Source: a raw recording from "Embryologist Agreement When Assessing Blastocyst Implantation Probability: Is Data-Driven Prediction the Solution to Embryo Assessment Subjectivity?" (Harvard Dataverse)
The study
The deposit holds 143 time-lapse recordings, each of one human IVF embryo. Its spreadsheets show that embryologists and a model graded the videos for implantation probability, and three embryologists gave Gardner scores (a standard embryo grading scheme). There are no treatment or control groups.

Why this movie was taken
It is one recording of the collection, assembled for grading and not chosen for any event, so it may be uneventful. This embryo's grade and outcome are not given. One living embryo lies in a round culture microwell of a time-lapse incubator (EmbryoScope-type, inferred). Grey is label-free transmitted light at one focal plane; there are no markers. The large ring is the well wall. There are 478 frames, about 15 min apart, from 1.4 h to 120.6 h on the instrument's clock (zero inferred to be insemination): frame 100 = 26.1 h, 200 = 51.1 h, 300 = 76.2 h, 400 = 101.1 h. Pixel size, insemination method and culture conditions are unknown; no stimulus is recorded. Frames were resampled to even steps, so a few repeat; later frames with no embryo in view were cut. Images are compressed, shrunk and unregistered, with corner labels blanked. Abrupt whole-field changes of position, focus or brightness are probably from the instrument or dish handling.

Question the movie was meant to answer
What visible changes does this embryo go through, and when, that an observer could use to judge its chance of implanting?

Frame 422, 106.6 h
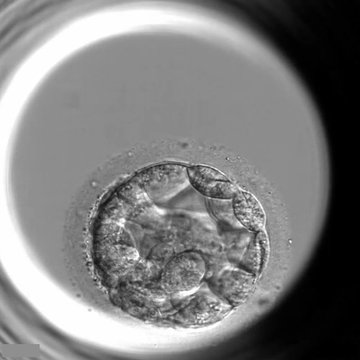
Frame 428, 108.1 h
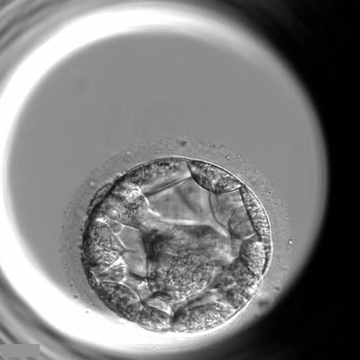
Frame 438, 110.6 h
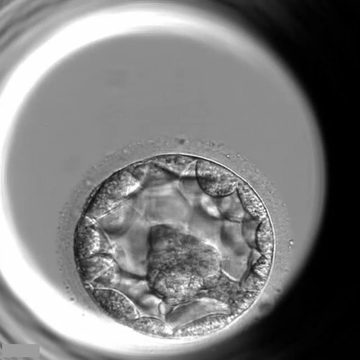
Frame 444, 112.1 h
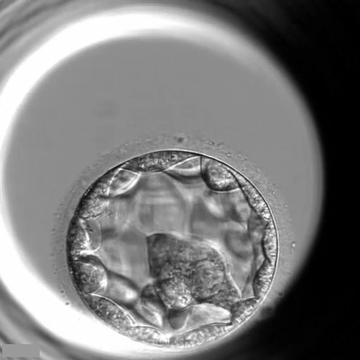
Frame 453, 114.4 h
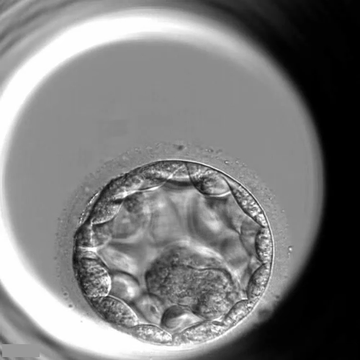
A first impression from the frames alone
Collapses stop although the blastocyst grows past the widths at which it had leaked. Seen: the embryo shrinks by about a tenth at 105.1-105.6 h and again in two steps at 112.9-113.9 h, at a larger width. By about 116 h it exceeds its second pre-collapse width, and it keeps widening to 120.6 h with no further collapse. Inference: a fixed size threshold, as loosely suggested in my summary, cannot explain this. The seal probably strengthened with stretch or time, wall stress fell as the zona yielded, or each leak had a local trigger such as a dividing or bulging rim cell. Established: in mouse blastocysts, junctions mature under lumen tension and mitosis can breach the wall. Width is not pressure, so a pressure threshold stays possible.

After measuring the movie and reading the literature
Embryo shrinks three times, then grows without shrinking
This human embryo shrank in three brief episodes while it inflated, then grew at least 10% wider than before with no detectable shrinkage in its last 6.5 hours on film, a quiet spell that chance alone could explain and that does not show its wall became tighter.

A blastocyst inflates by pumping fluid through its outer cell layer, and human blastocysts often leak, shrink and refill. The first reader saw two shrinkages, the second at a larger size, then growth past both with none, and inferred that no fixed size triggers a leak and that the seal strengthened, stress fell, or each leak was local.

The tests that claim needs mostly fail or cannot be run. The quiet stretch is not longer than chance: at the earlier rate it is expected 15-24% of the time, or 14-30% by a window test. Whether onset size rises across embryos could be tested in none of three other movies. Leak and junction assays are impossible here.

What is seen is solid but narrower. The embryo narrows 12% at 105.1-105.6 h and 11% at 112.9-113.9 h. A third episode, missed before, falls between: at 108.1-108.4 h width drops 2.7% and area 6%. It starts at 195 px, just below the first (198), so onset size rises in one of two comparisons. At all three onsets both edges move inward while the well drifts smoothly. The last step, 450-451, is different: mostly the left edge pulls in and partly returns a frame later.

Afterwards 0 of 26 intervals shrink. Synthetic shrinkage shows the measure would catch an episode like the smallest (12 of 13 at 2.7%) but not one of 1.5% (3 of 13). The same measure misread one real half-step, 417-418, and overstates sizes, so I use it for direction only. Two late dips in the ellipse fit are tracing slips by kymograph and eye. The embryo ends at 238-244 px, at least 10% above its largest onset; the bottom is out of view, so volume is not measured.

This embryo re-crossed both larger onset widths without shrinking there, so width alone was not a fixed trigger. Volume or pressure could be. The zona band thins from 16 to 6.5 px after the second collapse, but re-thickens with each shrinkage, as passive stretch would give. Rounded cells lie near some episodes, yet one follows its gap and another has no shrinkage. No mechanism is shown.

QCFV_894 shows one early contraction then long growth, with imperfect outlines. The nearest paper opened, PMC11247853, covers repeated collapses, re-expansion and these mechanisms. What remains unreported in what I read is a comparison of onset size between collapses of one embryo, and three episodes cannot supply it. The source paper was not accessible.

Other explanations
(a) Real decline in leaking as the trophectoderm seals or flattens: about 0.18. For: larger widths tolerated later; rim cells thinner by 478. Against: chance test above; the second episode began at a smaller width.
(b) Zona yields and changes the load: about 0.12. For: outer band 16->6.5 px after the second collapse. Against: the band re-thickens with each shrinkage, so thinning follows size; effect on trophectoderm load could go either way.
(c) Local trigger such as a rounding cell (not exclusive of the main explanation; about 0.3 that it contributed). For: rounded rim cell at the right edge at 428, inner cells rounding at 446-449, one-sided pull at upper left at 451. Against: the rounded cell there (452-455) appears after the gap; a bulging rounded rim cell at 462-468 has no shrinkage. Cells were not scored blind or counted.
(d) Fixed pressure or volume threshold: untested.
(e) Artefact: about 0.05 for the three onsets. At 416, 428 and 447 both edges move inward (-7/-7, -5.5/-3, -4.75/-5.5 px) while the well moves smoothly.

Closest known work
Nearest, opened: PMC11247853: 3288 blastocysts, AI-detected collapses, counts up to >=4, re-expansion mostly within 3 h; discusses failure under rising pressure and transient leaks when dividing cells round up (citing Huang 2016, not opened). Same phenomenon and candidate mechanisms. Differs: passages read do not compare onset size at successive collapses or test whether collapses cease; that is all that is left as new here, and one embryo cannot establish it.
PMC6993169 (opened): collapse >50% against contraction <50% of volume; cites Niimura 2003 that mouse blastocysts with consecutive weak contractions mostly reach hatching. Our events are contractions by this rule.
PMC10546075 (opened): meta-analysis; collapse during expansion, usually followed by re-expansion, mechanism unclear; differs as an outcome study.
PMC6993166 (opened): human contractions, attributed to fluid leaving through weak tight junctions; differs as a ploidy and implantation study.
PMC11595650 (opened): expansion and zona thinning in 2184 blastocysts; differs in not linking thinning to an end of collapses in the passages read.
PMC8933899 (found in a check, not opened): longitudinal blastocoel area.

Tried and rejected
Late ellipse dips at 465->466 and 471->472 as collapses: rejected as tracing slips. Well circle as a scale check: radius 145-149 px to frame 465, unreliable after, no correction applied. KOHP and late QCFV outlines: poor, not relied on. Aligned edge shifts as a size measure: rejected, used for sign only. Rounded cells as trigger: not established. Mouse pressure and mitosis papers were not retrieved, so those claims of the first reader are unchecked. Could processing have made it? Resampling to even steps can shift an onset by about one frame but no exact repeats were found from 395; compression and shrinking blur edges by a pixel or so, below the three onsets; the single focal plane and cropped bottom could hide a late change in height or a leak at the bottom.

